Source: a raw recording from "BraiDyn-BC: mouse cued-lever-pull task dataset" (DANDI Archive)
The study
25 water-restricted, head-fixed mice were trained over 15 sessions to pull a lever with the right forelimb within 1 s of a tone and hold it for a water drop. The collection was made to relate cortex-wide activity to movement and to behavioural change during learning.

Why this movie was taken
It is one of many recordings, not chosen for what it shows: awake female VG1-GC#66 (VGluT1-Cre::Ai162, 143 days old), training day 8. GCaMP6s in excitatory neurons is imaged through the intact skull and reports population calcium, not single cells. Olfactory bulbs are at top, visual cortex at bottom, left hemisphere on the left. Left panel: blue-excited fluorescence, fixed contrast. Right panel: blue minus violet dF/F against each pixel's 25th percentile in this clip, -4.1% (black) to +29.4% (white); some blood-flow signal may remain on vessels. The 199 frames cover 0-59.4 s, about 0.3 s apart, each averaging 9 raw frames, so faster events are blurred. Tones (0.2 s): 3.8 s (pull too short, no water) and 30.3 s (successful pull; water at 30.8 s). Longer pulling bouts include 4.0-6.8, 30.5-33.2 and 36.8-40.1 s; licks include 4.0-5.3, 30.5-32.8 and 38.5-41.2 s. Spatial scale not recorded.

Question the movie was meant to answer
Does activity across the dorsal cortex change around tones, pulls, licks, water or body movement, and if so where and when?

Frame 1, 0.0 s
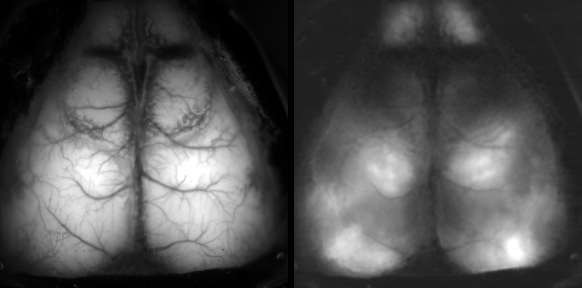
The excitatory neurons of the dorsal cortex, seen here with the olfactory bulbs, work as a linked sheet of sensory and motor areas that exchange signals within each hemisphere and, through the corpus callosum, between them. When these cells fire, calcium enters and GCaMP6s brightens, then fades over roughly a second. Each pixel pools many cell bodies, dendrites and axons, weighted toward the upper layers. The dark branching vessels absorb light, and are not silent tissue. The right forelimb is driven mainly by left motor cortex, so the recording asks whether tone, pull, lick and water engage that area selectively or recruit cortex broadly.

The cortex is already active 3.8 s before the first tone. Calcium is raised above each area's own low level in the paired central patches, probably limb and trunk somatosensory cortex, in posterior visual cortex, with a strong focus laterally on the right, and in the olfactory bulbs. Frontal cortex, including the more anterior motor areas, is comparatively quiet. The rough bilateral symmetry fits a shared brain state or body-wide feedback, perhaps from posture or spontaneous movement, better than a one-limb command. A single frame cannot show whether this activity is rising or decaying.

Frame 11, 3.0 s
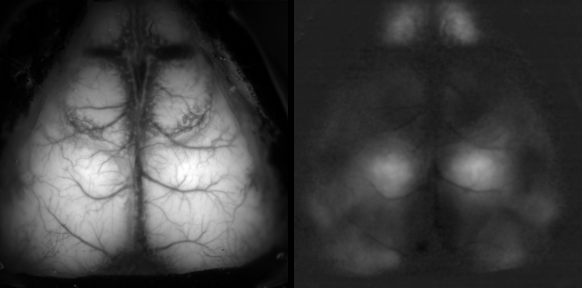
The cortex completes a spontaneous bout of activity and quiets before the tone, so this bout cannot be a response to it. The early activity was still rising: lateral visual cortex peaks first, at about 0.6-0.9 s on both sides, while the left central, probably limb and trunk somatosensory, patch peaks nearer 1.5 s. Most areas then dim sharply by 2.1 s and are low by 3.0 s. Because GCaMP6s itself takes about half a second to lose half its signal in other mice (PMC4177405), firing probably dropped soon after the peak.

The staggered peaks argue against a single uniform arousal signal. The load sensor under the body averages 2.5 times the session mean over 0-2 s and only 0.3 over 2-4 s, with no pull or lick, so a body movement or posture change, with sensory feedback from both sides, is the likeliest cause. The central patches brighten again slightly at 2.4-2.7 s and outlast the rest, suggesting continued somatosensory input. Anterior frontal cortex joins only weakly, near the midline. The olfactory bulbs stay almost steady while visual cortex falls, perhaps reflecting ongoing sniffing.

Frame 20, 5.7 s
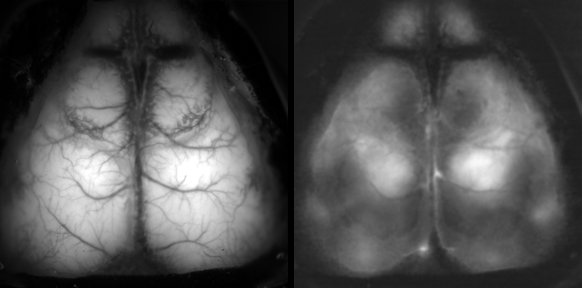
The excitatory network switches from a deep quiet state to broad activation as the animal responds to the tone. Calcium falls further by 3.6 s, and visual cortex reaches its low at 3.9 s. Right frontolateral and lateral parietal cortex brighten faintly at 3.6-3.9 s, around the tone and before the pull. By 4.2 s frontal-lateral, probably motor, and somatosensory cortex brighten together in both hemispheres, while visual cortex only climbs out of its trough, with its main rise beginning at about 5.7 s. Pulling and licking both start near 4.0 s, so tone, motor command and sensory feedback cannot be separated here. No water came, so reward delivery is not needed for this response.

The central somatosensory patches build most, and extend anterolaterally, probably through sustained limb, trunk and orofacial feedback; body load is twice the session mean over 4-6 s. The left patch begins to fade by 5.7 s, while the right stays brighter. This does not fit a purely contralateral right-forelimb command. Medial frontal cortex is recruited less. The sharp midline lines follow vessels, so they are probably blood-flow or motion residue.

The bulbs fall from 3.3 s, are lowest at 4.5-4.8 s, when the central patches are already bright, and recover only by 5.7 s, so they trail somatosensory cortex.

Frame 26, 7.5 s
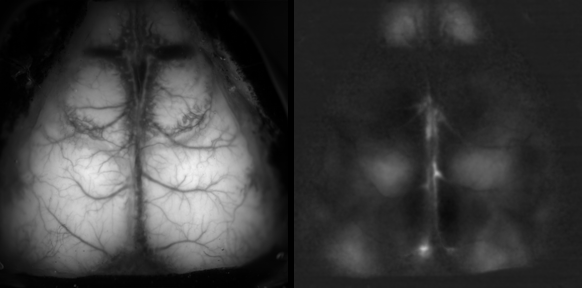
The cortex shuts down its movement-related response in stages, with frontal areas leaving first. Frontal and anterolateral cortex, probably motor and orofacial areas, holds its peak to 5.7 s, dims sharply from 6.0 s and is near its low level by 6.6 s, before the pulling bout ends at 6.8 s. Licking had stopped at 5.3 s, and GCaMP6s takes about half a second to lose half its signal in other mice (PMC4177405), so part of the frontal signal probably reflected licking or early effort rather than sustained pulling, though a motor drive that was strongest at pull onset would look similar.

The central somatosensory patches outlast frontal cortex, as in the spontaneous bout, and fade as pulling ends and body load falls from 2.0 to 0.7 times its mean, which fits continuing limb feedback plus indicator decay. The right patch loses its lead, so that asymmetry was temporary. Visual cortex holds its activity until about 6.6 s, then declines slowly. The bulbs peak at 6.0-6.3 s and lose nearly half their signal by 7.5 s.

Cortex beside the midline drops below its usual low level by 7.5 s, perhaps from reduced firing or uncorrected blood flow. The midline lines persist while the tissue dims, supporting a vascular or motion origin.

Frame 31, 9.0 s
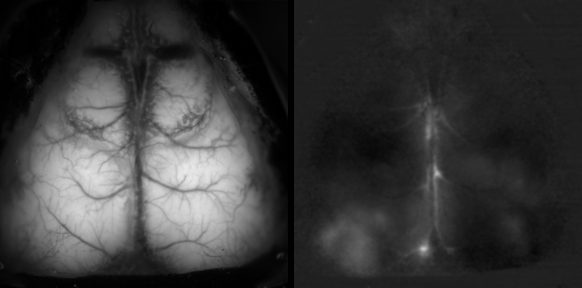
The cortex finishes leaving its movement-related state, and activity then reappears on one side only, in left posterior cortex. At 7.8 s, a second after the pulling bout, a brief right-weighted pulse brightens medial frontal cortex and spreads from the central somatosensory patch posterolaterally, probably toward whisker cortex. It fades from 8.1 s, and both central patches are nearly gone by 9.0 s. A small postural or whisker movement could drive it, but none is recorded here. Posterior midline cortex, probably retrosplenial, recovers abruptly with the pulse and stays raised, which favours a change in firing over slow blood flow as the reason for its earlier dip.

Visual cortex dims on both sides at 7.8 s. The left then rebounds from 8.7 s in several adjoining patches, probably primary and neighbouring higher visual areas, while the right stays low. This could be right-eye input or locally generated activity, and it argues against a global arousal change. The bulbs fall to near their low level, so their signal is not a steady background.

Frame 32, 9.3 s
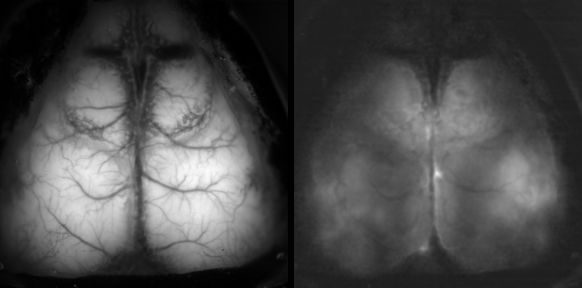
The cortex switches within one 0.3 s step from near-quiet to a broad, bilateral burst as the mouse begins an uncued 1.5 s pull at 9.3 s, without licking. Medial frontal cortex, probably secondary and medial primary motor areas, reaches about 14% above baseline on both sides, together with lateral parietal cortex, probably whisker barrel cortex, which is clearly strongest on the right (about 14%, against 8%). The central limb and trunk patches rise only to 7-9%, and frontolateral cortex to about 5%, so this onset differs from the pull-and-lick response. It resembles the right-weighted pulse at 7.8 s, but is larger and more frontal.

The whisker motor area is known to innervate barrel cortex heavily (PMC10860602), so whisking that accompanies the pull is plausible, though whiskers were not recorded here. Both regions rise within the same frame, which is also the frame of pull onset, so whether this is command or feedback is unresolved. The bulbs stay near their low level, which argues against a whole-field brightness change.

Left visual cortex loses its distinct patches as the burst begins, so that one-sided activity was brief.

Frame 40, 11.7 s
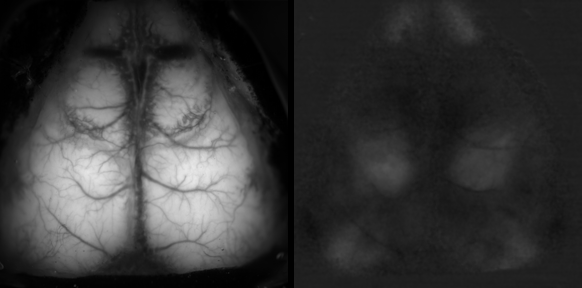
The cortex turns the frontal and whisker burst into a sequence that moves to limb, trunk and visual areas as the lick-free pull continues, then shuts down. At 9.6 s activity spreads across both hemispheres and the central somatosensory patches join. By 10.2 s medial frontal and probable barrel cortex are fading while the central patches and visual cortex brighten on both sides, staying strong through 10.8 s, when the pull ends. This handover argues against a uniform arousal signal. Body load rises from 0.7 times its mean over 8-10 s to 1.5 over 10-12 s, so a movement that began with the forelimb, and perhaps whiskers or face, and spread to the body probably produced it. Activity beside the posterior midline, probably in retrosplenial cortex, stays comparatively low.

The central patches reach 17-19%, approaching their level in the pull-and-lick bout, so the contrast with that bout is partly one of timing; frontolateral cortex, however, reaches only about 7%, half its level there. The bulbs join late, faintly at 9.6 s and moderately by 10.2 s, again trailing the central patches.

Most areas dim steeply between 10.8 and 11.4 s. Visual cortex instead peaks at 11.1 s, near 20%, then drops by 11.7 s, leaving the central patches faintly active, as after earlier bouts.

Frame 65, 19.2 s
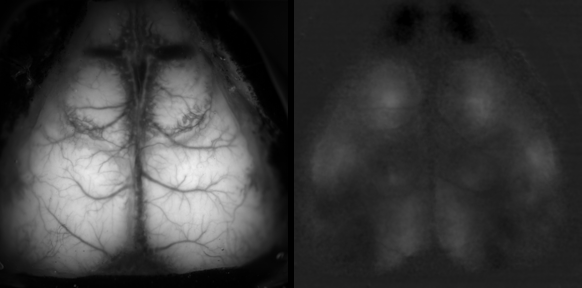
The cortex runs a pull-and-lick response without a tone, falls quiet, then fires frontal cortex just before the next pull. The earlier activity fades by 12.9 s, apart from a faint frontal flicker at 13.2 s. Pulling starts at 14.0 s and licking at 14.1 s, and frontolateral and central somatosensory cortex brighten together on both sides from 14.4 s, frontolateral cortex peaking near 9% at 14.7 s and the central patches near 16% at 15.0-15.3 s. Frontal cortex drops by 15.6 s, soon after licking (14.6 s) and pulling (15.3 s) stop, while the central patches, visual cortex and bulbs persist. This repeats the order of the first tone trial, so no tone is needed. Body load is 2.1 times its mean over 14-16 s and 0.1 over 16-18 s, and by 16.8 s nearly all activity has gone.

At 18.0 s only lateral visual areas stand out, more on the right, so left-sided dominance is not fixed. At 18.6 s frontolateral cortex jumps to about 12% on both sides with probable retrosplenial cortex, while the central patches lie below their usual low. It is fading by 18.9 s, and the next pull starts at 19.1 s, so this could be motor preparation, as cortex-wide activity precedes self-initiated pulls in other mice (PMC9671502), or an orofacial movement. By 19.2 s paired frontal foci, lateral parietal cortex and retrosplenial cortex are active, with the central patches weak. The bulbs are at their darkest from 18.0 to 19.2 s, well after the central patches went quiet.

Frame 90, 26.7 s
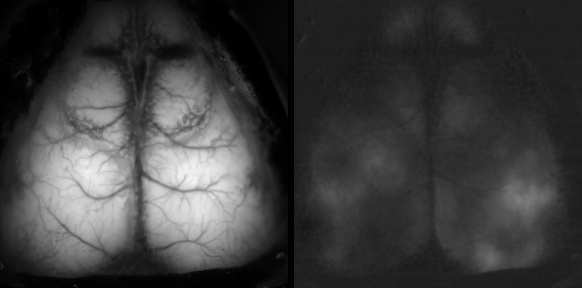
The cortex passes activity from frontal and retrosplenial areas to visual cortex, falls almost silent, then fires a strong frontal and lateral parietal burst around a short lick-free pull. The pull of 19.1-20.4 s brings only weak somatosensory activity, about 5% or less, so pulling need not drive these areas strongly. By 20.4 s visual cortex is strongly active on both sides, with right lateral parietal cortex, and it peaks near 16% at 20.7-21.0 s. Visual cortex outlasts the rest at 21.6 s, while somatosensory areas are already below their usual low.

By 22.8 s nearly the whole sheet is depressed, probably through a shared pause in firing, though residual blood-volume change could deepen it. Such a trough also preceded the first tone. Brief pulls at 21.6 and 23.3 s leave motor and somatosensory cortex low, and the central patches only flicker at 23.7 s.

At 24.6-24.9 s medial frontal and frontolateral cortex jump to 12-14% on both sides, with lateral parietal cortex, stronger on the right, and probable retrosplenial cortex, around a pull at 24.7-25.1 s. The central patches stay near 2%. This resembles the 9.3 s pull onset, so whisking or facial movement accompanying the pull is plausible, though not recorded. The burst fades by 25.5 s, leaving a right posterolateral focus. A weaker medial frontal and retrosplenial pulse at 26.1 s precedes a brief pull at 26.4 s, and by 26.7 s a left posterolateral counterpart and the left central patch join.

The bulbs, dark at 19.2 and 24.6 s yet near baseline in the cortical trough, do not simply mark a quiet cortex.

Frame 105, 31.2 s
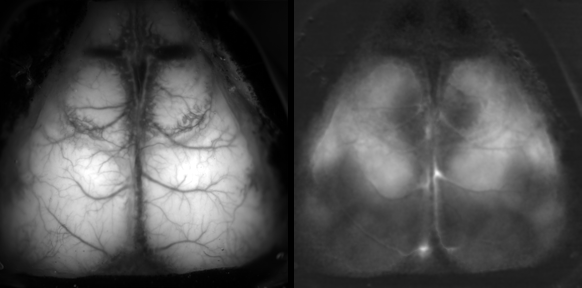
The cortex moves from a quiet pre-tone state, with frontal areas active, into a broad sensorimotor response to the rewarded trial. Right visual activity fades from 27.9 s and is nearly gone by 28.8 s, as paired medial frontal foci stand out. At 29.1 s activity shifts to anterolateral frontal cortex, probably licking-related motor areas, which reaches about 9% and holds through 29.7 s with probable retrosplenial cortex, while left lateral parietal cortex joins by 29.7 s and the central limb and trunk patches stay deeply depressed. All this precedes the 30.3 s tone, so it is not evoked. Body load is only 0.1 times its mean, so anticipation while still is possible; in other mice a focal frontal area stays active while licking is withheld (PMC8285666). A similar pattern occurred at 18.6 s, half a second before an uncued pull.

By 30.6 s, before water, frontal, lateral and central somatosensory cortex rise together on both sides. They strengthen by 31.2 s, probably through pulling, licking and orofacial feedback, with any water effect inseparable. Medial frontal cortex is now relatively spared, visual cortex stays low and no left forelimb dominance appears. The bulbs, darkest at 28.8-29.7 s, recover only partly. The bright midline vessels are probably blood-flow or motion residue.

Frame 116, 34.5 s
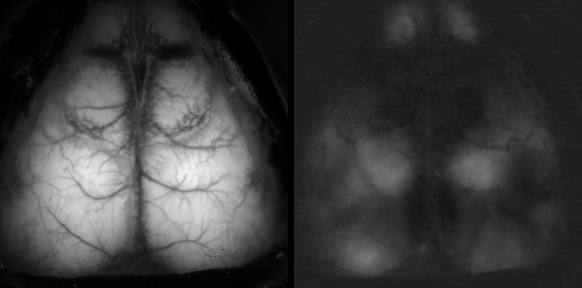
The cortex narrows its rewarded-trial response from a broad sensorimotor state to body-related areas, then hands activity to visual cortex and bulbs. At 31.8 s a brief focus brightens in the left anterolateral somatosensory patch, probably forelimb cortex, more than on the right. This is the first hint of the contralateral bias expected from right-forelimb pulling, so the lack of left dominance I noted at 31.2 s did not hold throughout.

Activity then concentrates posteromedially in both central patches, probably hindlimb and trunk cortex, peaking at 33.0-33.3 s as frontal cortex slowly fades. Late postural effort or bracing could explain this bilateral build-up. Paired posterolateral foci, perhaps auditory or temporal association cortex, also strengthen by 33.0 s, too late for a simple tone response.

Visual cortex and bulbs rise at 33.3-33.9 s, around pull end (33.2 s), perhaps with a change in behaviour or sniffing. By 34.5 s frontal cortex is silent, while weakened central patches, a left visual focus and the bulbs persist.

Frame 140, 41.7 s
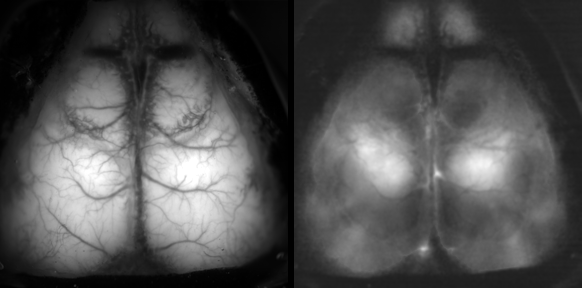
The cortex answers uncued pulling only weakly until licking and stronger body movement join. During a lick-free pull at 34.9-35.7 s frontolateral and lateral parietal cortex brighten modestly on both sides, to about 5%, with the central patches at 7-9%. All dim by 36.6 s. At the onset of the long pull (36.8 s) medial frontal, lateral parietal and probable retrosplenial cortex rise first, then a weak, broad response follows at 37.2-37.5 s, with the central patches near 10%. It lapses by 38.1 s although pulling continues, leaving a faint left-weighted central patch.

Frontolateral cortex brightens again from 38.4 s and licking begins at 38.5 s. By 39.3 s frontolateral and central somatosensory cortex are bright on both sides, the central patches reaching 20-26% by 40.5 s while medial frontal cortex stays spared. Pulling alone therefore gives a smaller response, but licking is not the only candidate: body load climbs from 1.2 times its mean over 36-38 s to 3.7 over 40-42 s. No tone or water occurs. Probable forelimb cortex is stronger on the right at 39.0-39.6 s, the side of the pulling limb, and on the left only from 40.8 s, which does not fit a simple contralateral command.

Paired posterolateral foci reappear at 40.5 s, further weakening a tone explanation; self-made sound or movement is possible. By 41.7 s the central patches outlast licking (41.2 s), while visual cortex and bulbs strengthen.

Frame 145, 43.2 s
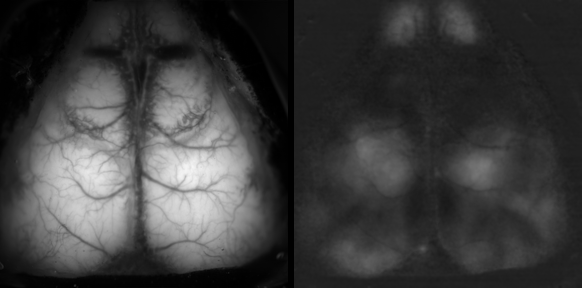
The cortex leaves its sensorimotor state, frontal areas first, while central somatosensory cortex and the bulbs fade more slowly. The central patches are still near their peak at 42.0 s, almost 2 s after the long pull ends (40.1 s) and 0.8 s after licking ends (41.2 s). A brief pull at 41.8 s and body load of 3.7 times its mean over 40-42 s show that the animal was still moving, so limb or trunk feedback probably kept the patches active. From 42.3 s they fall smoothly, as expected if firing has largely dropped and calcium is clearing. The two sides differ by body part: probable hindlimb and trunk cortex stays slightly brighter on the right by 42.9 s (14%, against 11%), but the anterolateral, probably forelimb, part stays brighter on the left (11%, against 8%), so a left forelimb bias outlasts the pull.

Visual cortex, stronger on the left, holds through 42.6 s as frontal cortex goes quiet, then declines, repeating the late handover after the rewarded trial. Probable retrosplenial cortex stays low throughout. The bulbs peak at 42.3 s and lose about 40% by 43.2 s, less than frontal cortex, so they again trail the cortical shutdown.

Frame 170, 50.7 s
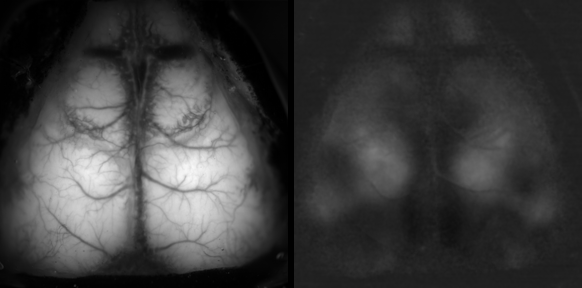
The cortex alternates between a body-related and a midline network, interrupted by a sudden visual burst. By 44.4 s the central somatosensory patches have sunk into weak, diffuse activity, while probable retrosplenial cortex and lateral parietal cortex rise, as a brief pull occurs. At 45.6 s visual and posterior parietal cortex are deeply depressed while frontal cortex is less affected, so this pause is regional, unlike the sheet-wide trough at 22.8 s. The central patches return almost alone by 46.8 s, after another brief pull at 45.9 s, perhaps with a limb or trunk adjustment.

At 47.4 s visual cortex jumps on both sides to about 28%, within 0.3 s of being near 5%. It is less than half that by 47.7 s and gone by 48.3 s. Probable retrosplenial cortex follows, near 10%, and the central patches barely respond. No tone, pull or lick occurs. The brain shifts very slightly in that frame, far too little to make such a signal, so a twitch, eye movement or sudden visual input is possible.

A broad rise including medial frontal cortex comes at 49.5 s, around a lick-free pull from 49.7 to 50.4 s. By 50.7 s activity lies in the central patches, frontolateral cortex and paired posterolateral foci, as retrosplenial cortex drops. This is a weaker version of the pull-and-lick response, so licking is not required; load rises to 1.4 times its mean over 50-52 s, which fits body movement. The bulbs stay raised through the posterior trough and darken from 47.7 s, after the central patches fade.

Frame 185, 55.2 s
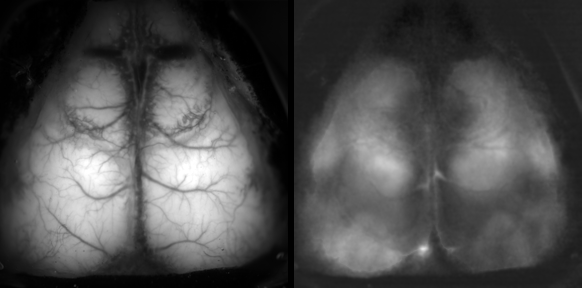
The cortex swings from the body-related network to the midline network, then enters a strong, sheet-wide active state as an uncued pull with licking begins. By 51.6 s the central somatosensory patches have collapsed and probable retrosplenial cortex is at its lowest, leaving a right visual focus. Retrosplenial and medial frontal cortex then recover, peaking near 53.1 s and standing out on both sides through 53.7 s while somatosensory cortex is depressed. At 54.0-54.3 s lateral parietal foci, probably whisker cortex, join them just before the pull.

A diffuse rise at 54.6 s coincides with the start of pulling (54.6-56.0 s) and licking (54.7-55.3 s). By 55.2 s frontolateral and central somatosensory cortex, far-lateral foci and visual cortex, stronger on the left, are all bright. Medial frontal and retrosplenial cortex rise little but stay raised, so the opposition between networks is only partial. Forelimb and orofacial command and feedback probably drive this, since the pattern matches earlier pull-and-lick responses, with earlier visual recruitment and again no tone.

The bulbs darken from 52.8 s and stay low, arguing against a whole-field brightness change. The bright posterior midline spot follows vessels, so it is probably blood-flow or motion residue.

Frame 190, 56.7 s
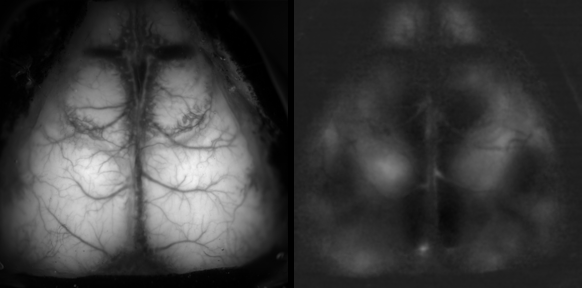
The cortex peaks and then shuts down its uncued pull-and-lick response, while the olfactory bulbs switch on. Frontolateral and far-lateral cortex peak near 55.5 s, just after licking stops (55.3 s). The central somatosensory patches stay strong until 56.1 s, as pulling ends (56.0 s), with the left more concentrated posteromedially, in probable hindlimb and trunk cortex. This repeats the sequence of the earlier pull-and-lick bouts, cued or not, so frontal drive with licking and pull onset, followed by limb and body feedback, fits better than anything specific to the tone. Visual cortex also holds until 56.1 s, more strongly on the left.

Most areas then dim steeply by 56.7 s. The central patches roughly halve or more in 0.6 s, close to the half-decay of about half a second measured for GCaMP6s in other mice (PMC4177405), so firing probably stopped almost at once. Medial frontal and probable retrosplenial cortex drop to or below their usual low, so the midline network does not take over as it did at 53.7 s.

The bulbs rise from dark at 55.2 s to bright by 56.1 s and stay raised as cortex dims, trailing the central patches as in earlier bouts, perhaps through sniffing after the lick. The posterior midline spot fades and returns out of step with the tissue, supporting its vascular or motion origin.

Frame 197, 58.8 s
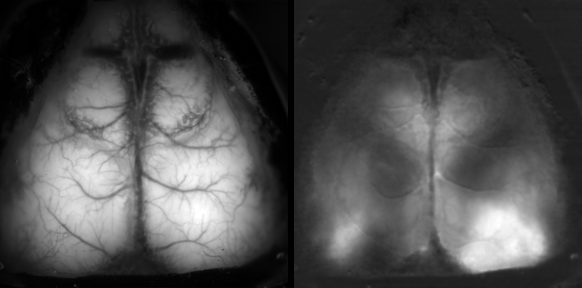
The cortex falls almost silent after the pull-and-lick burst, then restarts through a visual and midline network instead of the body-related one. The central somatosensory patches fade last, the left outlasting the right, and are nearly gone by 57.6 s. Probable retrosplenial cortex recovers faintly on both sides by 58.2 s. By 58.5 s lateral visual areas ignite together in both hemispheres, with weaker medial frontal activity. By 58.8 s the right focus has spread across most of visual cortex, near 27%, while the left stays confined laterally, and medial frontal and retrosplenial cortex have jumped to 11-16%.

The bilateral start argues against input to one eye alone. No tone or lick is recorded, and a brief pull starts only at 59.0 s, so the visual ignition precedes it. Like the visual burst at 47.4 s, it could reflect spontaneous network activity, an eye movement or an arousal shift; the medial frontal rise may also belong to the coming pull. Lateral parietal cortex joins, but the central patches remain relatively spared, so strong body feedback is unlikely. Raw right visual fluorescence also rises, so this is not just a subtraction effect.

The bulbs dim by 57.0 s and stay dark through the restart, so their late activation was brief.

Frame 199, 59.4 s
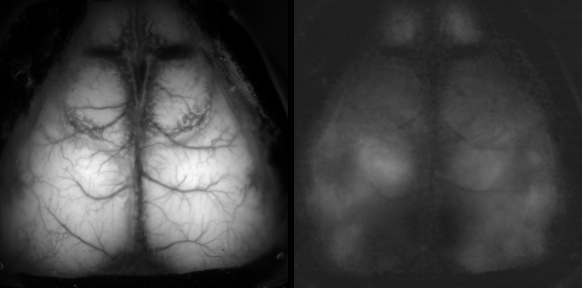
The cortex swaps its visual and midline network for the body-related one within about 0.6 s, as the mouse makes a brief lick-free pull (59.0-59.2 s). Visual activity collapses by 59.1 s, mostly on the right, while the left central somatosensory patch rises to about 12%. By 59.4 s that patch is the strongest cortical focus, the right one is weaker at about 8%, and medial frontal and probable retrosplenial cortex have fallen, retrosplenial lowest. This resembles the pattern seen near 50.7 s. The left bias is what a right-forelimb pull should produce through contralateral feedback, though the brighter part is probably hindlimb and trunk cortex, so a posture adjustment may contribute.

Right visual cortex also dims in the raw fluorescence, by more than half in 0.3 s, which is faster than GCaMP6s usually clears, so firing probably stopped abruptly and residual blood-flow or motion signal may exaggerate the drop.

The bulbs switch on from 59.1 s, as the central patches do. Across the clip, broad activity accompanies pull-and-lick bouts with or without a tone, and weaker or differently placed activity accompanies lick-free pulls, so it cannot be assigned to tone or water alone.

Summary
The excitatory neurons of the dorsal cortex act as linked, mostly bilateral networks, and GCaMP6s reports their pooled calcium. Over 59.4 s, cortex alternated between near-silence and broad activation.

Activity in central somatosensory and visual cortex filled 0-2 s, with strong body load. After a trough at 3.6-3.9 s, frontolateral and somatosensory cortex brightened together by 4.2 s as the failed pull and licking began. The same response came in the rewarded trial (by 30.6 s, before water) and in three uncued pull-and-lick bouts (14.4, 38.7 and 54.9 s).

In these bouts frontal cortex usually quieted first, while the central patches, probably limb and trunk cortex, persisted; visual cortex often rose or held late. Lick-free pulls were different: medial frontal and lateral parietal bursts at 9.3 and 24.9 s, modest activity at 35.7, 37.5 and 49.8 s, and almost none for the briefest. Frontolateral cortex also fired at 18.6 and 29.1 s, before movement. Between bouts, visual or midline networks took over, most abruptly in bilateral visual bursts at 47.4 and 58.5-58.8 s, and almost the whole sheet fell low at 22.8 s. At 59.4 s the left central patch was strongest, after a brief pull.

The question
Yes for pulls with licks and for body movement; not separable for tone and water. In all five pull-and-lick bouts frontolateral cortex reached 8-14% and the central patches 16-26%, on both sides. Without licks, pulls gave 0-19% in the central patches, and in the long uncued pull the response was weak until licking began at 38.5 s, although body load rose too. In a resting recording of the same mouse, licking without lever pulls also raised frontal and somatosensory cortex. Across 2 s bins, probable forelimb somatosensory activity follows body load closely (correlation about 0.9); visual and retrosplenial cortex do so weakly (0.2-0.4).

Each tone was followed within about 0.3 s by movement, water came once during movement, and uncued bouts look alike, so tone and water are not isolated. Left forelimb dominance was brief and inconsistent. Five such bouts, 0.3 s averaging and no whisker or face record limit conclusions.

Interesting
1. Retrosplenial and medial frontal cortex rise and fall together (correlation 0.82), largely independently of the central patches (0.3-0.4), and often just before or at the start of a pull (24.6, 54.3 s). This could be preparation, or whisking. Sure of the pairing, less of its meaning; it is not strict opposition. Film whiskers and pupil, then silence retrosplenial cortex.

2. The olfactory bulbs trail the central patches by about 0.3-0.6 s (correlation 0.8), staying dark at the 55.2 s burst but bright by 56.1 s; two other recordings of this mouse show the same coupling. Sniffing that follows movement, or feedback from cortex, might drive them. Fairly sure of the coupling, unsure of the cause. Record respiration and briefly block the nostrils.

3. Visual cortex can activate on one side (left, 9.0 s) or ignite on both (28% at 47.4 s, and 58.5 s) with no pull or lick yet under way. Eye movements, visual input or spontaneous activity could explain this. Confident it occurs, unsure why; track both eyes and repeat in darkness, checking the violet channel for blood-flow residue.

